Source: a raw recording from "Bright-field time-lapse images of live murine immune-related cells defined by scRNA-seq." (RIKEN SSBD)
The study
The depositors filmed single live mouse cells in bright field, then isolated each with an automated cell picker and profiled it by single-cell RNA sequencing, which gave its type. One set covers three cell lines (T cell, leukemia, hematopoietic progenitor); another covers primary blood CD4+ T, CD8+ T and B cells.

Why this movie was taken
It is one of many recordings in a collection linking the bright-field images of a live cell to its sequencing-defined type. This cell was typed as the leukemia line; the three lines were apparently imaged as a mixture (inferred from the file name). No treatment, stimulus or control is recorded; medium, temperature and substrate are unknown. Single panel, greyscale transmitted light, one focal plane, Nikon Ti2-E, 20x objective; no fluorescent marker, and brightness depends on optics and focus. 30 frames, 1 min apart, 0 to 29 min. Field 32 x 32 µm, enlarged 4x from 100 x 100 px (0.08 µm per pixel as shown), so fine detail is interpolated. The crop appears re-centred on the cell in each frame (inferred), so travel across the dish cannot be read and surroundings may shift. Any other cell in view is of unknown type.

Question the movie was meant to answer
No specific question is recorded; what do the shape, outline and internal texture of this cell look like over 29 min, and do they change?

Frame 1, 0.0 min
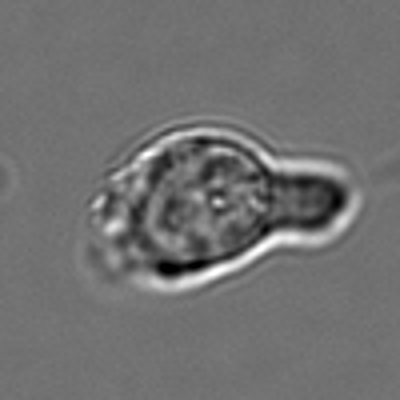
The cell is polarised rather than resting round: it is about 21 µm long, with a body about 12 µm wide and a different structure at each end. It was typed by sequencing as the leukemia line. Cells of this kind typically have a large nucleus, a thin rim of cytoplasm and a contractile cortex of actin and myosin under the membrane. In leukocytes generally, local actin assembly pushes the membrane out, while myosin contraction raises pressure and can drive cytoplasm into blebs or blunt pseudopods.

Here a smooth projection, about 6 µm long, extends from a narrowed neck and holds almost no granules, as expected where cytoplasm or actin gel excludes organelles. The large rounded compartment behind the neck, about 9 µm across with mottled contents, is probably the nucleus, its patches perhaps chromatin and nucleoli. At the opposite end, small granules or membrane folds crowd an irregular, poorly defined edge, which may be ruffling or a retracting rear. The clear projection could be a leading pseudopod, a stable bleb or a uropod; one frame cannot decide, and re-centring hides travel.

The intact outline and structured interior give no clear sign of death. With no stimulus recorded, the series tests whether this polarity persists, reverses or relaxes.

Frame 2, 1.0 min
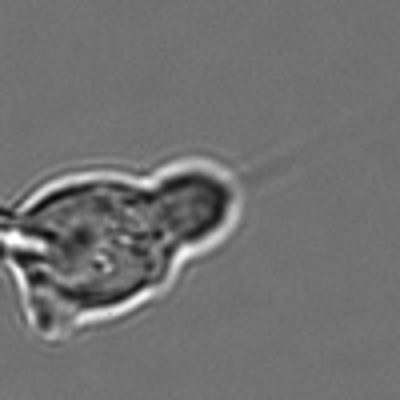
The cell stays polarised but remodels both ends within a minute, which favours an active, deformable cortex over a fixed shape. The smooth projection becomes shorter and broader, now about 5 µm each way, and bends relative to the body. Cytoplasm may be redistributing within it as its cortex relaxes or contracts. Granules gather at its base but remain sparse inside.

A faint straight strand runs beyond its tip, and part of it was already present at the start. It could be a retraction fibre or membrane tether, which would suit a trailing uropod, though it may be unrelated material out of focus.

At the opposite end, the ragged granular margin has given way to a small angular lobe and a thick ridge reaching the crop edge, either a new protrusion or fold or contact with a neighbour. The crop is now centred on the smooth projection instead of the whole cell, so the body's off-centre place says nothing about travel. The faint static pattern of the background does: relative to it the whole cell, projection included, has moved about 9 µm toward the lobed end, as expected if that end leads.

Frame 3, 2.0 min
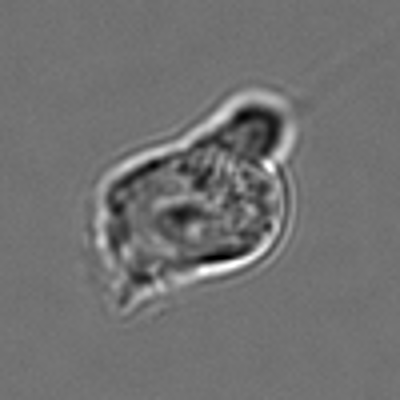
The cell keeps its two-ended polarity but redistributes its contents, probably as cortical contraction relaxes in one region and squeezes cytoplasm toward it. The smooth projection narrows to about 4 µm and is pushed to one side, while the body beside it bulges into a broad, rounded shoulder packed with granules. These are probably mitochondria and vesicles, still mostly excluded from the projection. The smoother zone toward the opposite end is the better candidate for the nucleus, its dark patch perhaps a nucleolus, so the earlier placement directly behind the neck now looks doubtful.

At that opposite end the thick ridge is gone and the angular lobe has become a thin, ragged point, suggesting a short-lived fold or ruffle. No neighbour is visible there, which weakens the contact idea. The faint strand still lines up with the projection's tip. In migrating leukocytes the nucleus is usually forward and the microtubule-organising centre behind it (PMC12307229, PMC2808253), so this layout mildly favours a uropod. The advance of the previous minute does not continue, however: relative to the static background the cell shifts about 7 µm back toward the side of the projection, so the leading end is not yet settled.

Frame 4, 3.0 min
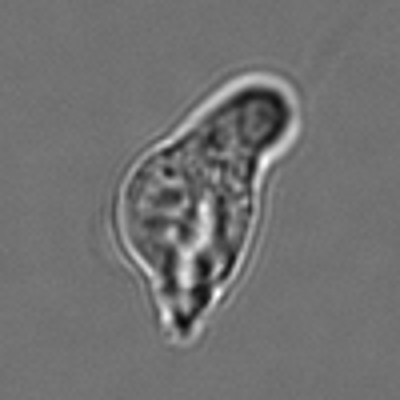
The cell straightens into a spindle, losing the granular shoulder within a minute while keeping its length near 21 µm; the body narrows to about 10-11 µm. Granules now fill the widened neck up to the base of the smooth projection, whose rounded tip still excludes them. Cortical contraction along the former shoulder, with relaxation at the neck, could drive this redistribution, although the cell rolling and showing another face would look similar.

The opposite end draws into a blunt cone, from which ridges and grooves, including a forked one about 8 µm long, run back into the body. They suggest membrane or cortex gathered into folds under tension, perhaps where this end is anchored or contracting, though a creased nucleus or focus change could contribute. The smooth nuclear candidate is no longer distinct, so its position is again uncertain. A narrow, puckered end could on shape alone be a retracting rear, but over the first 3 min the cell has moved about 12 µm toward it relative to the static background. A front that has briefly folded is therefore the better reading, with the smooth end still the likelier uropod.

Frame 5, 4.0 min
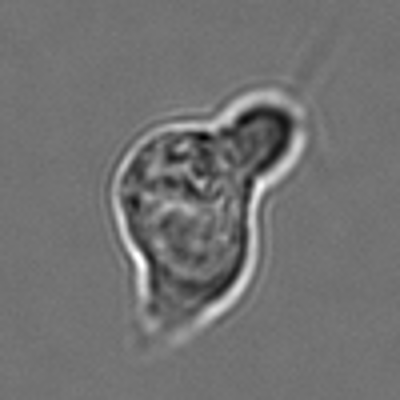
The cell bulges again beside the smooth projection, so the shoulder seen at 2 min was probably one phase of a recurring shape change. A sharp neck now sets off the projection as a granule-free knob about 5 µm long, while granules pack into the rounded shoulder. Renewed contraction around the neck could push cytoplasm and organelles back into the body, though cell rolling remains possible.

The folds at the opposite end have disappeared. That end now spreads into a pale tip whose outline fades, as expected of a thin lamella, although it may partly be out of focus. Just behind it, a rounded, mottled compartment about 7 µm across is the clearest nuclear candidate so far, with the granules between it and the knob.

This order of thin edge, nucleus, organelles and knob, with the faint strand again near the knob's tip, fits a uropod. Travel now supports it directly: within this minute the cell moves about 8 µm toward the pale tip, measured against the static background, and the knob follows.

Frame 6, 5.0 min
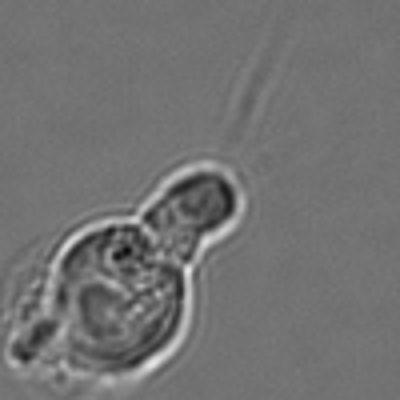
The cell pinches into two compartments, a rounded body about 11 µm wide and a longer knob of about 7 µm, probably because the cortex tightens at the neck while the body rounds up. Some granules have passed through the neck into the knob's base, leaving only its rounded tip clear. The knob therefore remains open to the body's cytoplasm, and the 4-min suggestion that neck contraction pushes organelles back into the body no longer fits this step.

The nuclear candidate still lies on the side away from the knob, with most granules between. Beyond it, the pale tip has become a ragged fringe with a dark, finger-like process nearly 5 µm long, probably a ruffling or folding lamella, though a touching fragment is possible.

The strand is now visible over about 11 µm and still points toward the knob, supporting a trailing tether and a uropod. The body is off-centre because the crop has centred on the knob, as at 1 min, but the cell has also truly moved: body and knob both advance about 15 µm fringe-first relative to the static background. Because the knob keeps pace, this is travel and not just stretching.

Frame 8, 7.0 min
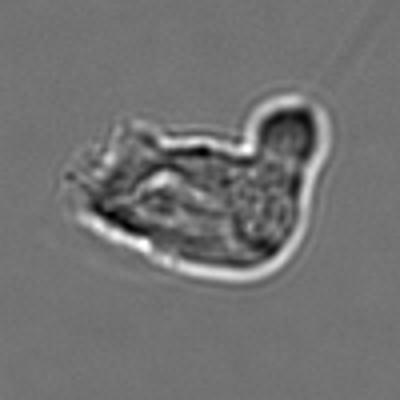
The cell turns by building a new front, into which the body then elongates. By 6 min the ragged fringe had given way to a thick process, about 4 µm wide and running out of view, on the side of the body away from the knob. By 7 min the body stretches about 20 µm along roughly that direction, ending in a broad, frilled edge. Actin assembly probably drives the edge while rear contraction pushes cytoplasm forward.

The rounded nuclear candidate, clear at 6 min with a nucleolus-like centre, is replaced by oblique folds. The nucleus may be creasing as it enters the narrower front, though folded cortex or a focus change could look similar.

The knob shortens to about 4-5 µm and sits nearly sideways to the body, while granules crowd at its base. The faint strand still points at it, so a uropod trailing a tether remains the best reading. From 5 to 6 min the knob moves about 6 µm along the line of the strand, which hardly shifts relative to the background, as expected of a tether held at its far end. In the next minute the cell moves about 13 µm along the new body axis, so the turn is one of travel as well as shape. The 5-min neck pinch was temporary.

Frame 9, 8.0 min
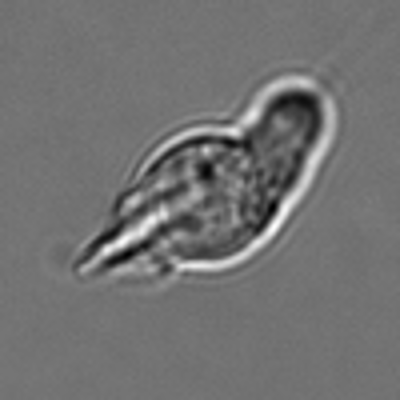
The cell abandons its broad front within a minute and gathers that end into a narrow process about 8 µm long, while the body behind it rounds up. Loss of actin-driven spreading together with cortical contraction could fold a thin lamella into such a ridge, although a sheet tipped on edge would look similar. A small, thin flap beside the process may be a remnant of the frill. Grooves run from the process into the body, recalling the folds at 3 min, so this end probably alternates between spreading and folding.

The knob lengthens to about 6-7 µm and lies nearly in line with the process again, giving a cell about 24 µm long. The bend seen at 7 min has straightened, but the turn has not been undone: the cell moves a further 8 µm on nearly the same heading relative to the static background. It can therefore advance while its front is folded. Granules stay concentrated at the knob's base and its tip remains clear; the faint strand still points there, keeping the uropod reading plausible. A compact dark spot in the body could be a nucleolus or a vesicle, and the nuclear boundary is not distinct.

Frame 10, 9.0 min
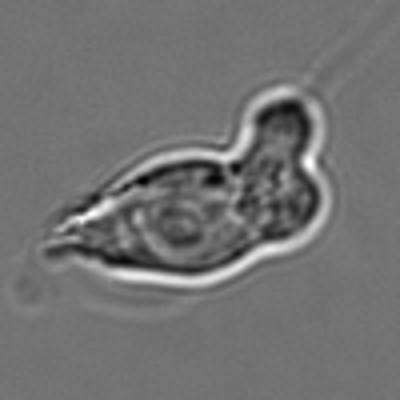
The cell sorts itself into three zones, probably as the cortex draws in around the rear of the body while the narrow process widens into a wedge that takes in cytoplasm. The nucleus is now the best resolved so far: an oval compartment about 9 µm long, holding a ringed, nucleolus-like centre about 3-4 µm across. Granules, probably mitochondria and vesicles, pack into a bulge behind it at a fairly sharp boundary, and the knob's tip stays clear. The dark spot seen at 8 min probably persists near the cortex, outside that centre, so a vesicle or droplet now fits better than a nucleolus.

The wedge tip keeps longitudinal folds, and a faint arc beside the body could be a very thin lamella, or an optical fringe. The knob, about 6 µm long, again bends away from the body axis. Paired faint strands now run about 9 µm from its tip, strengthening the retraction-fibre and uropod reading. The cell pauses while it rearranges: relative to the static background it shifts only about 2 µm, slightly backward, so this sorting of contents is not a by-product of fast advance.

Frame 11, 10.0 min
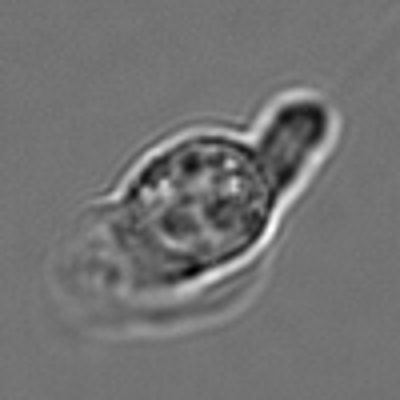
The cell spreads a new, thin front on the side away from the knob: within a minute the folded wedge gives way to a pale, faint-edged sheet reaching about 6-7 µm beyond the dense body and wrapping along one flank. Actin assembly probably flattens and extends this lamella. The faint arc noted at 9 min now lies farther out and borders this sheet, so it was probably a real lamella rather than an optical fringe. Mottled texture inside the sheet could be ruffles or entering cytoplasm.

Behind the sheet, the body rounds to about 11-12 µm and absorbs the granular bulge, suggesting that rear contraction moves organelles forward. The three zones at 9 min were therefore short-lived. Granules and dark patches now overlap, hiding the nuclear boundary; some patches may be nucleoli or chromatin.

The knob straightens into line with the sheet, about 7 µm long and nearly granule-free, and fainter strands still point at it. The cell ends its pause with an advance of about 15 µm, sheet first, relative to the static background. Lamella leading and knob trailing is therefore the direction of travel in this minute, not just a reading of the shape.

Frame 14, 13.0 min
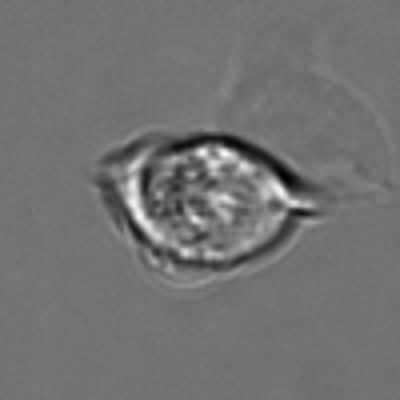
The cell keeps its front-and-knob polarity and continues sheet-first through 12 min; one minute later the crop shows a cell with no knob. At 11 min the lamella folds against the body and the knob shortens to about 4 µm. By 12 min a rounded, thin sheet spreads again, and the knob refills to about 7 µm, with granules at its neck and paired strands behind it. Front spreading and rear filling continue to cycle, probably through actin assembly and cortical contraction, while the cell advances 13 and then 6 µm per minute relative to the static background, ending about 82 µm from its start.

At 13 min the body is a compact lens, about 13 by 11 µm and full of granules, tapering to a short point, with a very thin fan about 14 µm across beside it. It lies 21 µm from the 12-min position and behind it, on the knob side. That would be a full reversal, faster than any earlier step (up to 16 µm), together with complete loss of the knob. Another cell entering the crop is therefore the better explanation, though a rapid reversal cannot be excluded. The inverted edge contrast adds little, since local focus or thickness changes can cause it.

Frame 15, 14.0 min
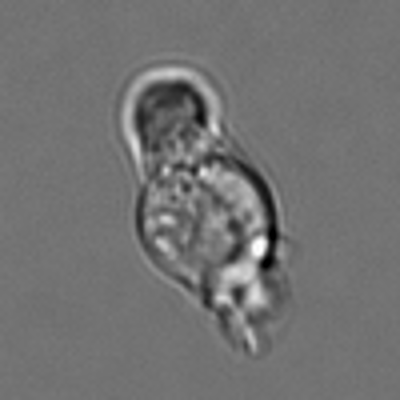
The cell in view again has the two-ended organisation: a rounded body about 11 µm wide, a blunt knob about 7-8 µm long and a ragged process about 6 µm long opposite it. This closely matches the shape at 12 min, but not the place. Relative to the static background it lies a further 19 µm in the direction of the 13-min fan, and so about 40 µm behind the 12-min cell after 2 min. The 13- and 14-min frames may show one cell that advanced into its own fan and then made a knob. Whether it is the cell followed up to 12 min is doubtful: that would need about 20 µm per minute against its earlier heading, and a knob with a strand also occurs in another recorded cell of this line.

Granules fill the neck and the knob's base, leaving its rounded end comparatively clear, so cytoplasm is continuous through the neck. The front is a tapered process with bright ridges and a faint flap, like the folded front at 8 min. Weak actin-driven spreading under continued contraction could produce this. A bright body beside the cortex may be a vesicle, droplet or fold. The nuclear boundary is uncertain, and no trailing strand is visible now, so the uropod reading gains no new support from it.

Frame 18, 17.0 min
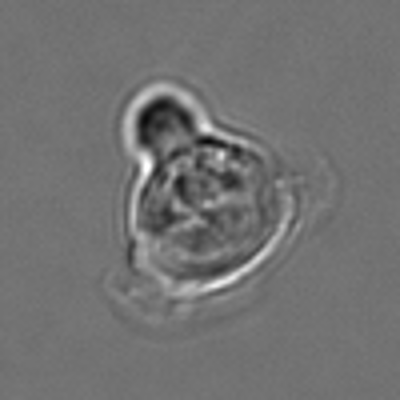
The cell rebuilds its thin front within a minute and then shifts its site, while the rear tightens. By 15 min the folded process had opened into a faint lamella about 11 µm across, with a spike about 4 µm long and a granular seam where the sheet meets the body. By 16 min that sector had mostly folded or withdrawn and another fan had spread on a neighbouring side. Thin sheets now flank a bright curved ridge, probably a thickened or folded margin. Competing patches of actin assembly could produce this shifting front, all still away from the knob.

The neck, full of granules at 15 min, then narrowed and largely cleared as the knob shortened to about 5 µm and the body widened to nearly 13 µm. Rear cortical contraction probably drove cytoplasm forward. Crowding in the body hides the nuclear boundary.

After moving about 6 µm in the first minute, the cell shifts only about 1 µm per minute relative to the static background from 15 to 17 min. It thus spreads fans in two directions without going anywhere, as expected when rival fronts compete or grip the substrate poorly. No clear trailing strand is visible.

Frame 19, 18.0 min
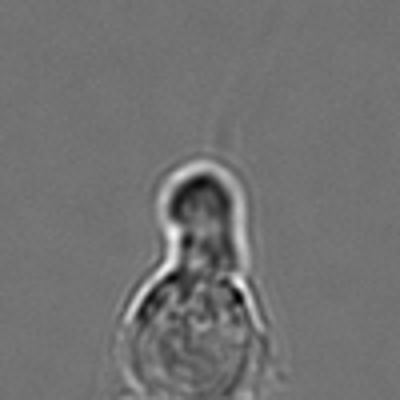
The cell lengthens its rear again and lets organelles back into it, reversing the tightening of 17 min. The knob with its neck grows from about 5-6 to 8-9 µm, and granules, probably mitochondria and vesicles, now fill the widened neck while the rounded tip stays comparatively clear. Relaxation of the neck cortex could admit them, but if the body is advancing while the rear is held back, it would also stretch the rear and leave organelles trailing.

The body holds a rounded, finely mottled compartment about 9 µm across, probably the nucleus, with granules crowded between it and the knob. Paired faint strands reappear behind the knob's tip, renewing the support for retraction fibres and a uropod.

The body looks displaced by roughly 12 µm only because the crop has centred on the knob. Relative to the static background the body advances about 6 µm, while the knob moves about 2 µm in that direction and a similar amount sideways or more. The body thus pulls ahead of its rear, which favours stretching of the neck over simple relaxation. Faint thin margins flank the body, but its front is out of view, so the lamella's state is unknown.

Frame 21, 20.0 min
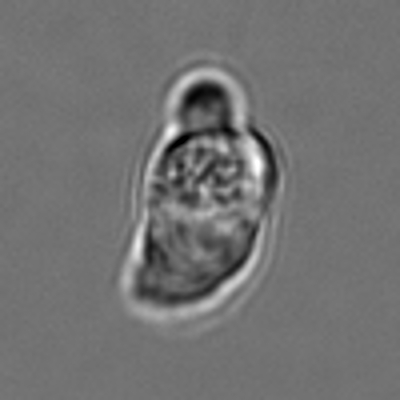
The cell takes its stretched rear back into the body, with most of the change in the second minute. At 19 min the knob and neck are still about 8 µm long, but the neck tapers and has fewer distinct granules. By 20 min the neck is gone, leaving a clear knob about 5 µm long on broad shoulders. Granules, probably mitochondria and vesicles, pack into a band just inside its base. Rear contraction probably drove this. The strand runs behind the knob at 19 min. At 20 min only about 4 µm behind the knob is in view, with a barely traceable line in the same direction, so release of a tether cannot be inferred.

Ahead of the granules lies a smoother zone about 7 µm long, probably the nucleus, though its boundary is unclear. The front, back in view, is a blunt, smooth edge with one corner and no broad lamella, suggesting a pause in sheet-like spreading. A crescent beside the knob could be a small bleb or a cortical fold. The whole cell is about 20 µm long. Relative to the static background it advances about 2 and then 5 µm, and the knob itself moves about 4 µm forward in the second minute, so the rear is retracting while the cell moves front-first without a visible sheet.

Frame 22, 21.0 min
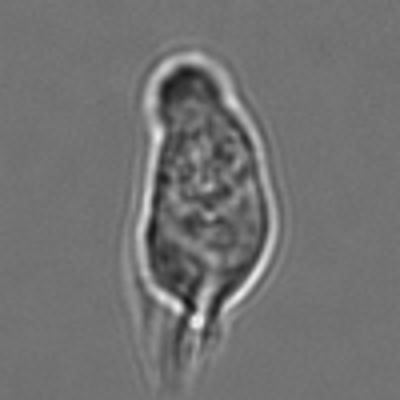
The cell extends thin membrane again from the end away from the knob, ending the pause seen at 20 min, but gathers it into pleats instead of an open fan. The blunt edge narrows to a pinched base, where grooves and a bright spot, probably a tight fold, meet a streaked veil about 6 µm long. Renewed actin assembly may have pushed out a sheet while cortical contraction drew its base together, as in the folded fronts at 3 and 8 min. The streaks could instead be retraction fibres of a withdrawing end, but in this minute the cell advances nearly 6 µm toward the veil relative to the static background, and the knob follows by about 5 µm. The pleated end is therefore still the front.

The knob broadens to about 5-6 µm and merges into a tapered body with little shoulder, as if the neck cortex had relaxed. Granules disperse from their tight band toward mid-cell, though the knob's tip stays clear, and the smooth nuclear zone loses its outline. The crescent beside the knob is gone, so it was a short-lived bleb or fold. No strand is distinct behind the knob, where little space is in view.

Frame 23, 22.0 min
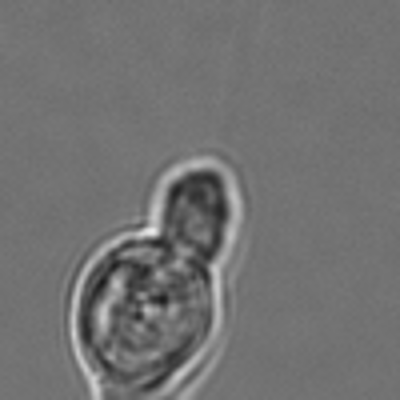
The cell pinches itself back into a rounded body and a long knob, reversing the tapered shape of 21 min within a minute. The body rounds to about 11-12 µm across, while the knob lengthens to about 7-8 µm behind a sharp neck and tilts off the body axis. Renewed cortical contraction at the neck probably pressed cytoplasm both ways, as at 5 min. Mottled cytoplasm now fills much of the knob, and a few granules sit in the neck, so the two compartments remain connected.

Most granules gather near the centre of the body. A pale curved band along one flank could be a nuclear edge or a cortical fold, and the nucleus is not distinct.

At the opposite end, a process about 6 µm wide replaces the tight pleats and leaves the crop, with a thin margin along one flank, so the front appears to be reopening. The body looks some 8 µm displaced only because the crop is again centred on the knob, as at 18 min. Relative to the static background the visible cell advances only about 2 µm, so this change is mainly one of shape.

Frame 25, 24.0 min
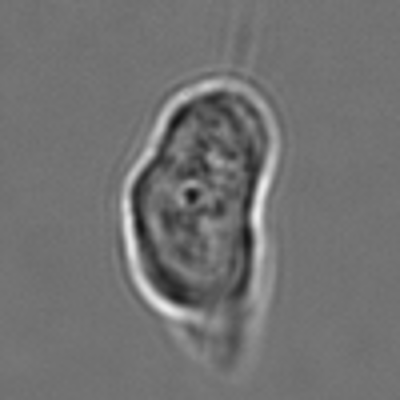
The cell opens its neck and merges the knob into the body, so its constriction again proves reversible. By 23 min the knob has swollen to about 8 µm wide and granules have flowed in, while the cell bends like a kidney; by 24 min only shallow indentations remain in a body about 19 µm long. Relaxing neck cortex, with contraction elsewhere, probably let cytoplasm and organelles through.

At 23 min a thin, pale flap fills the angle beside the knob, then vanishes within a minute. It could be a small lamella or a flattened bleb, so thin membrane can also form near the rear for a short time.

The front rounds up without a visible sheet, then extends a folded veil about 5 µm long, while paired strands trail from the opposite end. The cell moves veil-end first throughout, by about 6 and then 3-4 µm relative to the static background, so losing the knob's outline does not abolish its front-rear polarity. Curved lines in the front half probably mark the nucleus; the ringed dark spot behind them could be a vesicle or a nucleolus.

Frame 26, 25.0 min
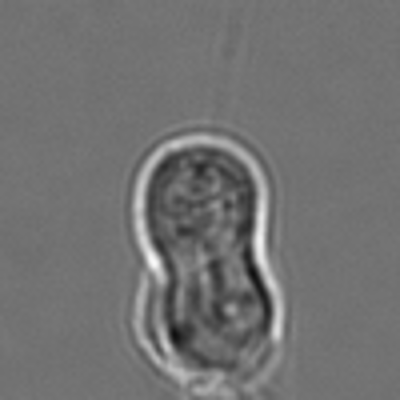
The cell tightens a broad waist around its middle and takes an hourglass shape, so the merging at 24 min was only a pause between constrictions. This time the rear compartment is as large as the front one, about 10-11 µm wide, and mottled contents fill almost all of it instead of stopping short of a clear knob. Cortical contraction at the waist, about 8 µm wide, probably divides the cell after organelles have already flowed rearward.

At the front, the narrow veil has given way to thin sheets along both flanks, joined by a bright, crumpled margin. Renewed actin assembly probably widened the lamella, which now partly wraps the body.

Lengthwise streaks run from the waist into the front half, where curved lines suggested the nucleus at 24 min. They could be a creased nucleus or cortical folds, and the coiled texture in the rear lobe makes a rearward nucleus possible too. The strands behind the cell are fainter. Relative to the static background the cell advances about 5 µm front-first; the strands keep their line to within about 1 µm while the rear edge withdraws along it, as expected of a tether held behind a moving rear.

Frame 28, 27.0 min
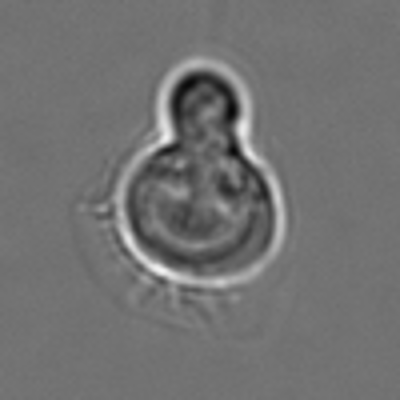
The cell drives most of its rear contents forward and shrinks the rear back into a knob, so the even hourglass of 25 min was another short-lived stage. By 26 min the rear lobe, about 10-11 µm wide, has shrunk to about 8 µm, while the front body rounds up. By 27 min the body is about 13 µm across and the neck has narrowed to about 5-6 µm. Contraction of the rear cortex probably squeezed cytoplasm and organelles through the neck, though some mottled contents remain in the knob.

The front is folded and partly out of view at 26 min, with a flap along one flank. It then opens into a very thin fan reaching about 4 µm beyond the body, probably through actin assembly. Short radial ridges at the fan's base and a small spike beside it may be ruffles or bundled actin.

Curved boundaries now outline a compartment about 8 µm wide in the front body, probably the nucleus, with granules between it and the neck. This makes the rearward nucleus suggested at 25 min less likely, though a brief passage cannot be excluded. Relative to the static background the cell moves less than 2 µm per minute, so this is redistribution within a nearly halted cell.

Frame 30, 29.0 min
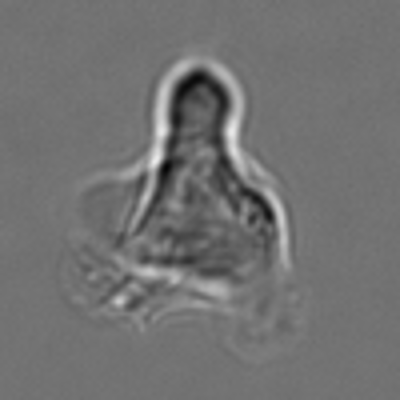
The cell spreads its front far beyond the rounded body, which collapses into a wedge. At 28 min the thin fan shifts to the opposite flank, with two spikes between. By 29 min thin membrane spans about 19 µm, with pleats on one side, a faint fan on the other and a bright transverse ridge, probably folded lamella, where they meet the body. Patchy actin assembly probably flattens the front and draws in cytoplasm.

A narrow double contour on one flank widens into a clear pocket about 5 µm across. It could be a lamella or a flattened bleb, its inner line being the body edge or old cortex.

The knob sheds most of its mottled contents, so rear contraction probably continues. Granules sit in the neck and one shoulder; the cup-shaped nuclear boundary, still visible at 28 min, is lost.

The widest front of the recording brings almost no travel: the cell shifts about 1-2 µm per minute relative to the static background and the knob stays within about 1 µm, much as at 15 to 17 min. Spreading alone is thus not enough for advance; adhesion or rear release may be limiting. Front-and-uropod remains the best reading.

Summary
The cell in view behaves like an amoeboid leukocyte, with a thin, changeable membrane front at one end and a blunt, granule-poor knob at the other. Actin assembly probably spreads the front, while cortical actomyosin contraction shapes the neck and moves cytoplasm between body and knob; neither was labelled.

The knob is present at 0 min. A neck pinches it off at 5 min while a few granules enter its base, and the opposite end keeps changing: a broad frilled edge at 7 min, a folded process at 8 min, an open sheet at 10 min, pleats at 21 min. The rear is equally plastic: it lengthens and takes in granules by 18 min, shortens by 20 min, merges into the body at 24 min, becomes half of an hourglass at 25 min and is a knob again by 27 min. At 29 min the front spans about 19 µm and the body forms a wedge.

The faint static pattern of the background shows travel despite the re-centred crop, provided the stage returned to the same place each minute. The cell moves mainly front-first with the knob trailing: about 82 µm net from 0 to 12 min, with steps up to 16 µm, and about 32 µm net from 14 to 29 min, with pauses at 15 to 17 and 26 to 29 min. This makes the knob a functional rear and supports a uropod. Several apparent forward shifts (1, 5, 18, 22, 25 min) exaggerate or distort travel because the crop centred on the knob or rear lobe.

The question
This movie partly answers it. Shape, outline and visible texture clearly change, often within a minute, while the two-ended organisation largely persists. Compare 0, 5, 21 and 29 min for shape, 8 and 10 min for the front, and 24 to 27 min for the neck. Granules shift between body, neck and knob, but the nucleus is only intermittently distinct (best at 9 min), so changes inside it cannot be judged.

Continuity is uncertain. At 13 min the knob is missing and the cell lies 21 µm behind the 12-min position; at 14 min a knobbed cell lies about 40 µm behind it. The crop may have switched to another cell at 13 min and stayed there, so the two halves may show two cells; a fast reversal by one cell is less likely. Of two other recordings of this line, one shows a similar knob and strand and the other a cell that rounds up, so these features need not identify either the individual or the line.

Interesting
1. The neck acts as a reversible gate: granules stop at it, pass into the knob, then return (5, 24 to 27 min). Cycles of cortical contraction could drive this. The shape cycle is clear, but the mechanism is a guess, and cell rolling contributes an unknown share. Image myosin and mitochondria in 3D, then inhibit ROCK or myosin II.

2. The front alternates between open sheet and folded ridge within about a minute (8 to 10, 14 to 16 min), and its spreading is not tied to speed: the cell advances 8 µm in the minute its front folds (8 min) and 15 µm with an open sheet (10 min), yet nearly stops while fans spread (15 to 17, 27 to 29 min). Competing actin patches or poor adhesion could explain this. I am fairly sure of the uncoupling, less of its cause. Film an actin reporter every few seconds, inhibit Arp2/3, and vary the adhesive coating.

3. Faint strands repeatedly line up behind the knob (5, 9, 18, 24 min). From 5 to 6 and 24 to 26 min they nearly keep their line while the rear withdraws along it, but from 7 to 9 min they swing with the knob. A tether fixed mainly at its far end fits better than a fibre stuck along its whole length. Confidence is moderate; paired lines may be fringes of one strand out of focus. Use a membrane dye, the uropod markers CD44 or ERM proteins (PMC2808253), and uncropped tracks, which would also settle whether the cell was switched at 13 min.

